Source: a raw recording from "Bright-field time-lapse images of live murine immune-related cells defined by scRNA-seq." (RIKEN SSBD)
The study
The depositors filmed single live mouse cells in bright field, then isolated each with an automated cell picker and assigned its type by single-cell RNA sequencing. One set covers three cell lines (T cell, leukemia, hematopoietic progenitor); another covers primary CD4+ T, CD8+ T and B cells from blood.

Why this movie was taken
It is one of many recordings in a collection pairing live cell images with sequencing-defined types. This cell was assigned to the T cell line; the three lines were apparently imaged as a mixture (inferred from the file name). Nikon Ti2-E, 20x objective, greyscale transmitted light, one focal plane, no fluorescent marker; brightness is optical contrast and depends on focus. 30 frames, 1 min apart, 0 to 29 min. The field is 32 x 32 µm, enlarged 4x (bicubic) from 100 x 100 px, so fine detail is limited (0.32 µm per original pixel). The crop appears re-centred on the cell in each frame, so travel across the dish cannot be read. Contrast is fixed; no frames were dropped or averaged. No treatment or control is recorded; medium, temperature and substrate are unknown.

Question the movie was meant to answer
What do the outline, surface and internal texture of a single live cell of this type look like, and do they change over 29 min?

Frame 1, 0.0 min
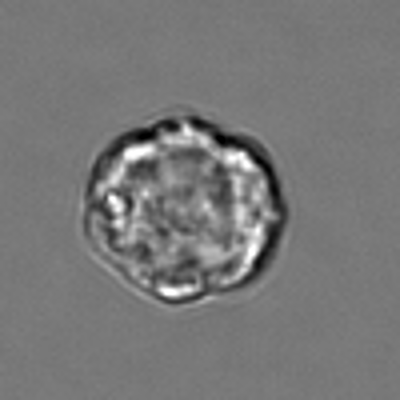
This is a single mouse cell that sequencing assigned to a T cell line. Beneath its plasma membrane lies the cortex, a thin actin and myosin II mesh tethered to the membrane by linker proteins such as ezrin and moesin. In lymphocytes generally, cortical tension rounds an unattached cell, while local actin assembly pushes out ruffles and microvilli, and pressure swells blebs where the cortex weakens or detaches. Inside, a large nucleus normally leaves only a narrow rim of cytoplasm for mitochondria and vesicles. With no recorded stimulus, the movie tests how much this surface and interior rearrange spontaneously over 29 min.

The cell is now rounded, with no leading edge or trailing uropod, so it is not polarised for crawling. At about 15–16 µm across it is far larger than a resting T cell (roughly 6–8 µm), as expected of a growing, cycling line. Its margin is scalloped into several shallow lobes with a small point on one side, suggesting an uneven cortex; broad ruffles or low blebs would both fit. A refractile body near one edge is probably a vesicle, vacuole or lipid droplet. The mottled centre probably includes the nucleus, but its envelope cannot be traced. The continuous outline and textured interior suggest an intact cell, though one frame cannot prove viability.

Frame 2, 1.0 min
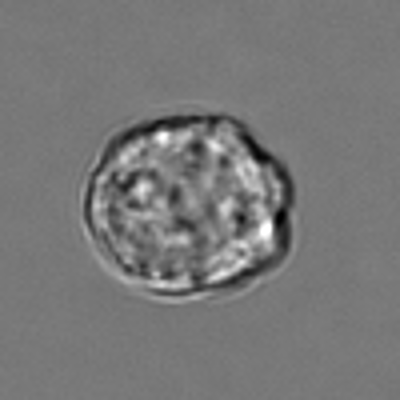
The cell is remodelling its surface within a minute, so the lobes seen at the start were transient deformations rather than fixed shape. The scallops along most of the margin have flattened, while the side that carried the small point now has two low bulges separated by a notch. The cell has become slightly oval, about 16.5 by 14 µm, with little change in projected area, which fits redistribution of membrane and cytoplasm rather than swelling.

Underneath, myosin II is probably pulling some regions flat while actin-driven ruffles or low, pressure-driven blebs push out others. Both can turn over within a minute or two in lymphocytes, so this sampling cannot separate them, and rolling of a loosely attached cell could also bring new lobes into profile.

The interior is also rearranged: a refractile spot now lies further from the edge, perhaps the earlier body displaced inward. A small focus change could contribute to the altered texture. One bulging side is not yet evidence of a leading edge.

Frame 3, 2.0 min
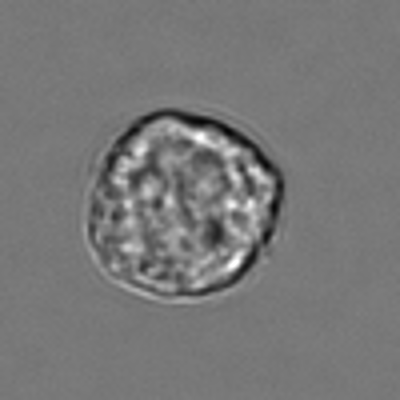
The cell has pulled in most of the paired bulge within a minute and rounded up again, now about 15.7 by 14.8 µm. One blunt corner remains on that side, with a small break in the contour below it where the notch may have been, and another low corner has appeared about a quarter-turn away. Bulges that rise and fall this quickly, without building into a front, argue against a developing leading edge. Probably actin and myosin II are reassembling beneath the bulged membrane and drawing it back while tension shifts elsewhere; rolling could still contribute.

The interior has changed as much as the margin. Bright granules, probably vesicles or mitochondria, now line much of the periphery around a smoother central area crossed by a curved dark line. That line could be a fold or edge of the nucleus, but a slight focus shift or rotation could also expose it. Individual granules cannot be matched confidently between frames, so organelle transport is not established.

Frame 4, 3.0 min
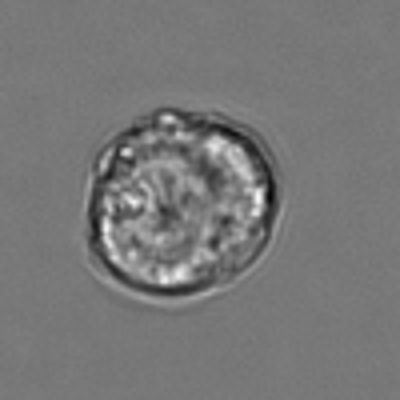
The cell has drawn in the remaining blunt corner and become nearly circular, about 14.7 µm across, while its surface activity has shifted to smaller, separate sites. A knob roughly 2 µm wide now stands where the second low corner was. Nearby, a pale crescent lies outside a dark line at the margin, and on the opposite side a smooth, thin-edged bulge contains few granules. Clear pockets like these fit small blebs, where membrane lifts off the cortex and fluid enters before organelles do. Folded ruffles seen edge-on would look similar, and none has been followed through growth and retraction. Their scattered placement further weakens the case for a leading edge.

Inside, granules ring a smoother, off-centre area about 8–9 µm wide, partly bordered by a faint arc. This is probably the nucleus, with dark creases that could be envelope folds. Its clearer appearance may reflect rotation or a focus shift rather than nuclear movement.

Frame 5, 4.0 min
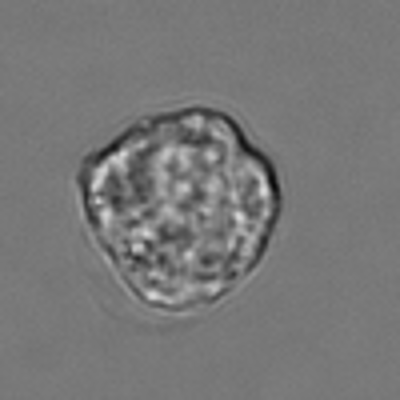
The cell has lost its near-circular shape within a minute, so rounding at 3 min was a pause in surface remodelling rather than a settled state. It is now an angular body about 16 µm across, with two flattened flanks, a small pointed shoulder and a shallow indentation between two broad lobes. The knob, pale crescent and clear bulge are no longer recognisable. Probably the membrane at those sites was drawn back while cortical contraction flattened neighbouring areas and pushed cytoplasm elsewhere, although rotation could also have hidden them. Projected area is only slightly larger, within tracing error, so swelling is not needed.

A faint line runs inward from the indentation, perhaps a surface fold continuing across the cell. It is one-sided and gives no evidence of division. The smooth central area and its arc have given way to mottling throughout. Such abrupt loss favours rotation or a focus shift over nuclear change, and keeps the nuclear identification tentative. With several competing lobes, the cell still shows no stable front.

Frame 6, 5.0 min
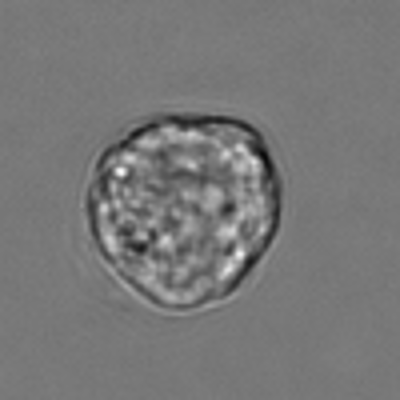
The cell has pulled in its pointed shoulder and filled the indentation between its two broad lobes, rounding to about 15.5 µm across. Its surface is still active: a smooth, low lobe with few granules now bulges near the former indentation, set off by a shallow dip, and a small notch marks the margin near the lost shoulder. A clear pocket like this fits a low bleb filling with fluid ahead of organelles, though a broad ruffle is possible. Probably myosin II is drawing in some areas while pressure or actin assembly lifts others.

One flank stays flattened and the opposite lower flank has straightened, so not all of the contour is remodelled each minute. This makes wholesale rolling a less complete explanation, but does not exclude partial rotation.

The faint inward line has vanished with the indentation, consistent with a transient surface fold. A bright refractile body, probably a vesicle or lipid droplet, now stands out near the margin; refocusing could have revealed it. No front has formed.

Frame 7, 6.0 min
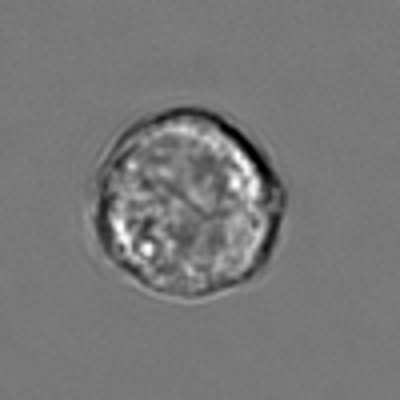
The cell has smoothed most of its outline, and its surface activity has shrunk to small sites. The low lobe and its dip are gone, and the flattened flanks have largely rounded out, so the one that seemed to persist at 5 min was not fixed. The body is about 15 µm across. A knob 1–2 µm wide with a pale interior now interrupts one side, and a narrow clear crescent separates the margin from a dark inner line on the opposite shoulder. Both could be small blebs or ruffles, with cortical tension probably rounding the rest.

Inside, a dark line about 5 µm long crosses a smoother central area, then bends. A similar line appeared at 2 min, and its return favours a lasting nuclear fold or cleft that comes into view as the cell rotates or focus shifts. A heavier dark rim also suggests refocusing. The bright body deeper inside the margin may be a different granule, since a weaker spot remains near the earlier one's place.

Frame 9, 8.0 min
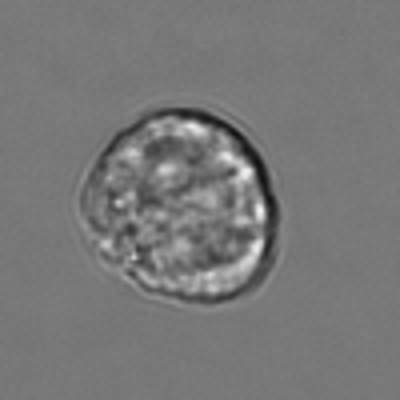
The cell went through another full cycle of deformation, drawing out into a blunt triangle about 16 µm across by 7 min, then rounding most of its outline again by 8 min. The knob was gone by 7 min, so it lasted only a minute or two at most. Contraction probably flattened the three flanks and pushed cytoplasm into the corners, before cortical tension relaxed them into a curve.

The bright refractile body held nearly the same place from 6 to 7 min while the margin changed around it. That favours true cortical remodelling over rolling for that step. By 8 min it can no longer be identified with confidence, so rotation or refocusing may have contributed then.

Activity now concentrates on one side, where a smooth, granule-poor lobe bulges beside a ragged, notched margin. A low bleb next to folded membrane would fit, though it is not yet a leading edge. The dark central line has vanished, so the nuclear fold remains tentative.

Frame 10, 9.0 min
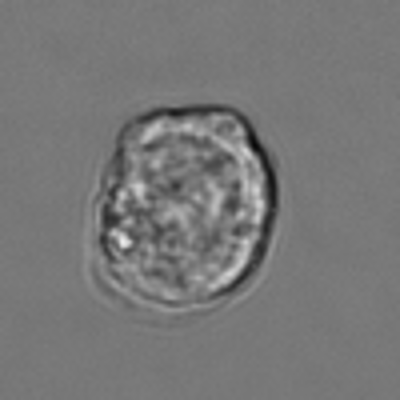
The cell has pulled in the smooth lobe seen at 8 min and pushed out a broad, blunt cap about a quarter-turn away, so its dominant bulge has again failed to persist and build a front. It is now slightly elongated, about 16 by 14.5 µm. The ragged margin beside the old lobe has smoothed, while a stepped, irregular flank now lies between it and the cap. Probably contraction is displacing cytoplasm into the cap, though partial rotation could also bring it into profile.

The cap contains granular texture and a ring-like body 1–2 µm across, perhaps a vesicle, so it is not an organelle-free new bleb. An arc beneath it continues inside one flank, leaving a thin outer rim. This fits the edge of a large nucleus and modestly strengthens the 3 min identification, but cortex left beneath lifted membrane could look similar. A refocused outline may help reveal it. The bright body near the stepped flank cannot be matched securely to earlier ones.

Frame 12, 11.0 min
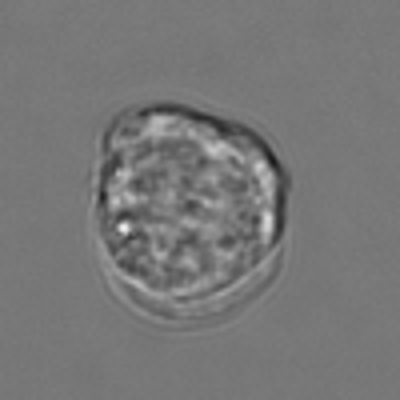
The cell has pushed out a broad, clear crescent along the flank opposite the old cap, its widest granule-poor protrusion so far. By 10 min the cap had spread into a blunt corner and a shoulder containing granules, while a pale rim 1–1.5 µm deep already ran along the opposite flank below a notch. By 11 min the notch had smoothed out and the rim had become a crescent, about 14 µm wide but only about 2 µm deep. A sharp arc separates it from the granular body. A wide, low bleb fits, with membrane lifted off the cortex and the old cortex or body edge left as the arc. A thin actin-rich ruffle that excludes organelles fits equally well; defocus fringes may exaggerate its depth. It is too recent and shallow to call a leading edge.

A bright refractile body stayed within about 1 µm of its place in all three frames, favouring local remodelling over rolling. The large rounded central region, still partly rimmed by granular cytoplasm as the margin changed, further supports a nucleus.

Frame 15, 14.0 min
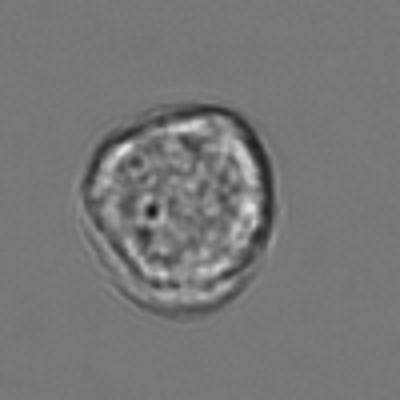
The cell has kept its clear crescent on the same side for at least three minutes, longer than any earlier protrusion. The crescent narrowed toward one flank by 12 min, was little more than a thin rim at 13 min as the outline became angular, then broadened again to about 2 µm by 14 min. Repeated protrusion there would fit renewed ruffling or blebbing through a weak stretch of cortex. This is a first hint of asymmetry, but not a leading edge: the body is not elongated, and a tilted cell could show a similar border.

Compact bodies, probably lipid droplets or dense vesicles, became strongly dark at 13 min. At 14 min the darkest has a neighbour about 2 µm away and a weaker ring about 4 µm away on the other side. Faint spots at 12 min, about 3.5 µm apart, suggest that the outer two shifted together by about 3 µm, which favours partial rotation over independent transport. One of those spots lay within 1 µm of the bright body seen at 11 min, so the larger dark body is probably the same one with its contrast reversed by focus, and its darkening need not mean new contents.

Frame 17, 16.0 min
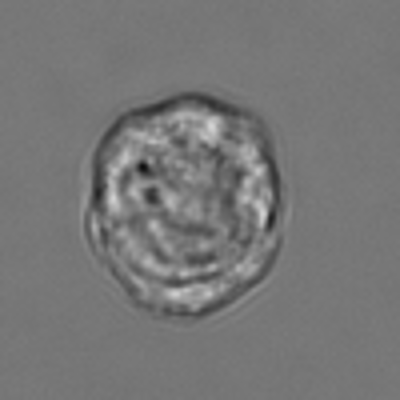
The cell lost its clear crescent and then pushed out a deeper cap on the same side, so that flank is a recurring site of protrusion rather than the home of one lasting structure. By 15 min the cell had rounded to about 15.5 µm, leaving only a small nub there, and a dark fold cut inward from the opposite margin. By 16 min the fold was gone and the cell had lengthened to about 17.5 by 15.5 µm. Contraction elsewhere is probably forcing cytoplasm into a weak stretch of cortex.

The new cap, nearly 3 µm deep, contains bright texture, unlike the earlier clear crescent. Organelles may have entered, or ruffled membrane may be overlapping in depth. Nested arcs beneath it could be folded membrane or the nuclear edge. Side bulges and a blunt opposite pole still argue against a committed front.

Two dark bodies lay about 2 µm apart at both 15 and 16 min, the same spacing as the darkest body and its near neighbour at 14 min. They may be that pair carried across the cell together, but texture alone cannot prove their identity.

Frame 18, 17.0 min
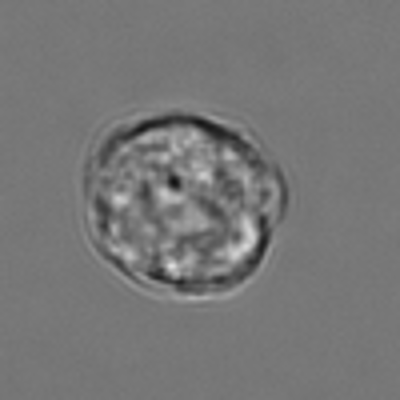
The cell has pulled in its deep cap within a minute, leaving only a low strip about 1 µm deep on that flank, so even its largest protrusion did not become a front. Along the cap's axis the cell shortened from about 17.5 to 14–14.5 µm, leaving a nearly round body; its longest dimension, about 16 µm, now lies crosswise and includes a new bulge. Myosin II contraction of cortex rebuilt beneath the cap probably drove cytoplasm back into the body. Projected area fell by roughly 15–25%, depending on where the edge is drawn, which probably means the cell became taller rather than lost volume; its thicker, darker margin would fit, though refocusing could contribute.

About a quarter-turn away, that smooth bulge, some 5 µm wide and 1.5 µm deep, stands beyond a notch. Its thin edge and mostly clear interior fit a bleb, perhaps swollen by pressure as the cap emptied, although a ruffle remains possible.

Only one compact dark body stands out, nearer the centre. It may be one of the 16 min pair, shifted by rotation or cytoplasmic flow. The nested arcs vanished with the cap, as folded membrane would, but interior lines come and go with focus, so a nuclear edge is not excluded.

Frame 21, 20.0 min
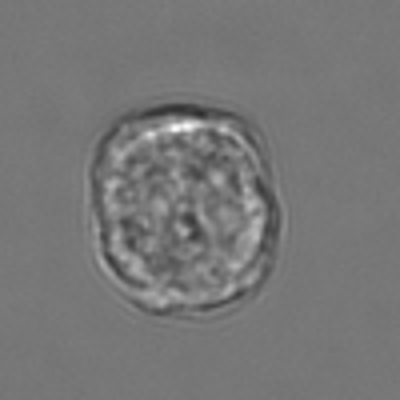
The cell kept reshaping every minute, and its 17 min bulge did not simply retract. By 18 min it had widened along the flank into a clear skirt about 2 µm deep while the body became angular. By 19 min it had shrunk to a narrow rim, with a pale rim on the opposite shoulder. A bleb edge peeling along weak cortex would fit, as would a travelling ruffle.

The cell is now a rounded oblong, about 16.5 by 15 µm. It has regained much of its lost projected area, supporting a height change at 17 min. A bright arc 1–1.5 µm inside the margin could mark the cortex or a granular body boundary beneath a clear rim.

Three dark bodies lay in a row at 18 min, about 2 µm apart, so the cell again shows a small cluster like that at 14 min. One intensely dark body followed at 19 min, then a ring-like one about 1.5 µm away, probably the same body refocused. Rotation or focus may be hiding the others; fusion is not established.

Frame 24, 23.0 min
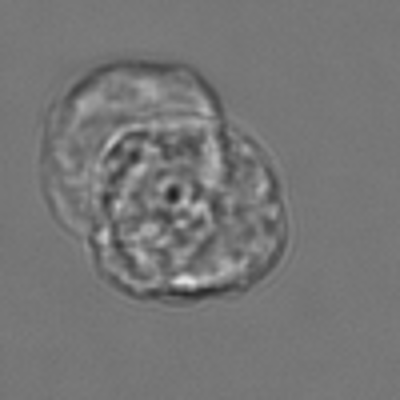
The granular body and a smoother, paler lobe have moved apart over three minutes, steadily rather than in the earlier one-minute cycles. A cap about 3 µm deep at 21 min became a broad dome by 22 min. It now stands about 5 µm beyond the body and is about 14 µm wide, while projected area has grown by roughly a third.

Their outlines cross at 22 min, and the lobe's edge seems to continue into the body at 23 min, so the two probably overlap in depth. Either one cell is pushing a large, organelle-poor bleb or lamella over or under itself, or a second cell is sliding out from beneath it. No separate cell was seen approaching, but stacked cells could have been there from the start.

The 20 min inner arc probably belongs to the granular body's own boundary. If two cells are stacked, some earlier crescents and the large apparent size would partly reflect overlap, so the single-cell reading is now uncertain.

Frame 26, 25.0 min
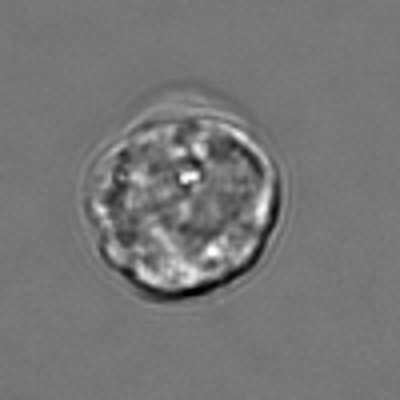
The cell has withdrawn most of the pale lobe in two minutes, undoing the separation seen up to 23 min. By 24 min the lobe's edge had pulled back only 1–2 µm and still reached 2–4 µm beyond a compact granular body, but it had faded to a nearly featureless veil with about half its former edge contrast. The granular body sharpened in the same minute, so focus moved relative to the cell, and part of the fading may be defocus rather than thinning. By 25 min only a low cap about 10 µm wide and 2 µm deep can be seen, and the body is nearly round, about 15.5 µm across.

This weakens the two-cell reading from 23 min, because a second cell should keep its nucleus and granules. A thin lamella or large bleb of one cell, partly above or below the body, fits better, although a neighbour slipping back out of focus is not excluded. Myosin II contraction probably drew it in, and the heavy dark margin opposite the cap would fit a taller, steeper edge.

Two adjacent dark bodies at 24 min may be the bright doublet now near the same place, with contrast reversed by focus. A smoother area beside it could be nucleus.

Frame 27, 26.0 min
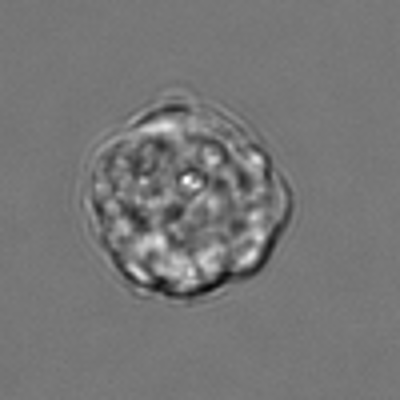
The cell has finished drawing in most of the pale lobe and gone back to scattered surface activity. The cap is reduced to a strip about 5 µm wide, while the smooth, heavy margin opposite has broken into shallow lobes separated by two notches. On an adjacent flank, a clear bulge about 1.5 µm deep has appeared, and a thin rim covers the shoulder between it and the old cap. Low blebs or ruffles fit both. Contraction that emptied the lobe may have raised pressure and lifted membrane at other weak sites, though the order cannot be resolved at one-minute sampling.

The bright doublet stayed within about 0.5 µm of its place, so local cortical remodelling explains this step better than whole-cell rolling. Its two parts tilt differently now, perhaps through a small turn or focus change. The smoother area beside it has become mottled, leaving the nuclear identification tentative. No second granular body has emerged, so a single cell remains the simpler reading.

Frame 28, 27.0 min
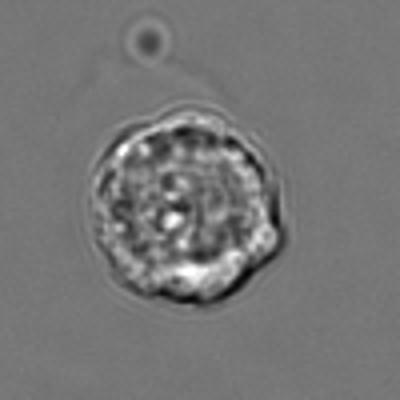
The cell has kept its surface turning over while staying round, about 15.5 µm across. The clear side bulge from 26 min has flattened, and a blunt corner containing granular texture now stands just beside it, so cytoplasm may have refilled a bleb there or a neighbouring lobe may have shifted. The deep notches opposite the old cap have mostly smoothed out, while a low, pale cap about 6 µm wide and 1 µm deep lies near the remnant strip. Contraction and renewed protrusion again seem local, with no front.

Inside, a rim of bright granular cytoplasm partly encloses a smoother region with curved lines, which fits a nucleus. The brightest body lies about 3.5 µm from the doublet's earlier place; if it is the doublet, rotation or flow moved it, but smaller bright spots nearby leave its identity open.

An out-of-focus round object about 2 µm wide has appeared some 5 µm outside the cell. Below it, a very faint, tent-shaped edge stands about 1.5–5 µm beyond the flank that carried the large lobe. It resembles the 24 min veil, so a thin, defocused sheet may have spread there again or never fully withdrawn. The object could be a drifting particle or shed vesicle; no detachment was seen.

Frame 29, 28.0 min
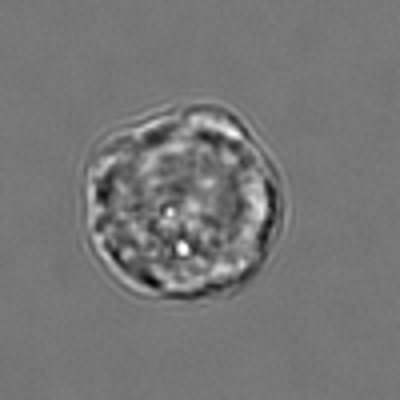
The cell has pulled in its blunt, granular corner within a minute while staying about 15.5 µm across, so local cortical contraction probably returned that cytoplasm to the body. The low cap persists as a lobe about 5 µm wide, now set off by a sharper notch, and the adjacent flank has flattened. These changes fit tension shifting between neighbouring patches of cortex, still without a front.

Two compact bright bodies lie about 3 µm apart, each within 1 µm of a bright spot seen at 27 min, but the brighter one is now nearer the margin. If they are the same pair, focus swapped their prominence and little rolling occurred; otherwise the brightest body moved about 2.5 µm. Granules crowd one half of the cell, beside a smoother region that fits an off-centre nucleus.

The outside object and its arc have gone, which favours a drifting particle, though a veil could have been withdrawn.

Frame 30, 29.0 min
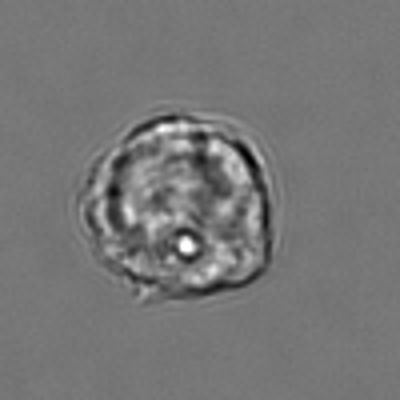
The cell ends the recording still reshaping its surface, without having built a lasting front. Within a minute the notched cap has been drawn in, one flank has straightened into a blunt corner, and a shallow double-edged lobe about 1–1.5 µm deep has appeared on another side. Near that lobe a ragged tag about 1 µm long now projects, perhaps a folded ruffle or a short retraction fibre. Myosin II contraction and local protrusion probably continue side by side; the body has shrunk slightly to about 15 by 14.5 µm, which could reflect a rise in height.

The brightest body stayed within about 0.5 µm of its place, favouring cortical remodelling over rolling. It looks larger and dark-ringed while its smaller neighbour has gone, more likely refocusing than fusion. A smoother, partly rimmed region beside it again fits a nucleus.

Continued activity with an intact outline suggests a living cell, and no division was seen in 29 min.

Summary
In an unattached lymphocyte, actin and myosin II beneath the membrane generally keep the body round, while local actin assembly or internal pressure pushes out ruffles or blebs. This cell fits that picture, although neither protein was imaged. From 0 to 9 min its body, about 15 µm across, repeatedly became lobed, angular or oval and rounded again, often within a minute; elsewhere a bleb typically swells in 10–30 s and retracts over 1–2 min (PMC4632591). From 11 to 14 min a clear crescent recurred on one flank, thinning at 13 min. A deeper cap pushed out there at 16 min and was withdrawn by 17 min, as projected area fell by roughly a fifth, probably because the cell became taller. From 20 to 23 min a pale, granule-poor lobe spread about 5 µm beyond the granular body on the opposite side and projected area grew by about a third. By 24 min it was a faint veil and by 25 min a low cap, though a faint edge showed again on that flank at 27 min. Small lobes kept turning over to 29 min. Granules surrounded an intermittently visible smoother region, probably the nucleus. No stable front, uropod or division appeared.

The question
The movie answers partly. The outline is clearly not fixed: it is scalloped at 0 min, smoother and rounder at 5 min, edged by a clear crescent at 14 min, greatly extended at 23 min and compact again at 29 min. The surface carries transient lobes, notches and clear rims, but blebs cannot be told from ruffles at this resolution and sampling. The interior is granular, with compact refractile bodies; its texture usually changes beyond recognition within a minute, and focus and rotation prevent reading that as organelle movement. The nucleus is never securely outlined, and at 23 min a second overlapping cell cannot be excluded. Nor is this cell typical of its type: three other cells of the same line, traced the same way, were smaller (about 155–175 against 215 µm² projected area), changed outline less each minute, and showed no comparable increase in projected area.

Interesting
1. The large lobe (20–25 min) grew over several minutes, unlike the one-minute cycles. It could be a thin lamella or giant bleb, or an overlapping neighbour; I favour one cell, with low to moderate confidence. Its fading at 24 min coincided with a focus change, so how fast it withdrew is uncertain. Membrane and nuclear dyes with fast z-stacks would count cells, and an F-actin reporter would separate lamella from bleb.

2. Protrusion recurred on one flank from 11 to 16 min, which could mark locally weak cortex or weak, transient polarity. Confidence is low, since rotation could shift sites and the later lobe arose on the other side. Imaging F-actin, myosin II and phosphorylated-ERM proteins (membrane–cortex linkers) in 3D, then inhibiting myosin II or Arp2/3, would test this.

3. A compact body that was bright at 11 min gave way to a faint dark spot within 1 µm at 12 min and a strongly dark body about 3 µm away at 13 min; compact bodies were bright again from 25 min. They may be a few lipid droplets or dense vesicles changing contrast with focus; confidence is moderate for the focus effect, low for identity and later continuity. A neutral-lipid dye, a lysosome dye and a focus series would test it.

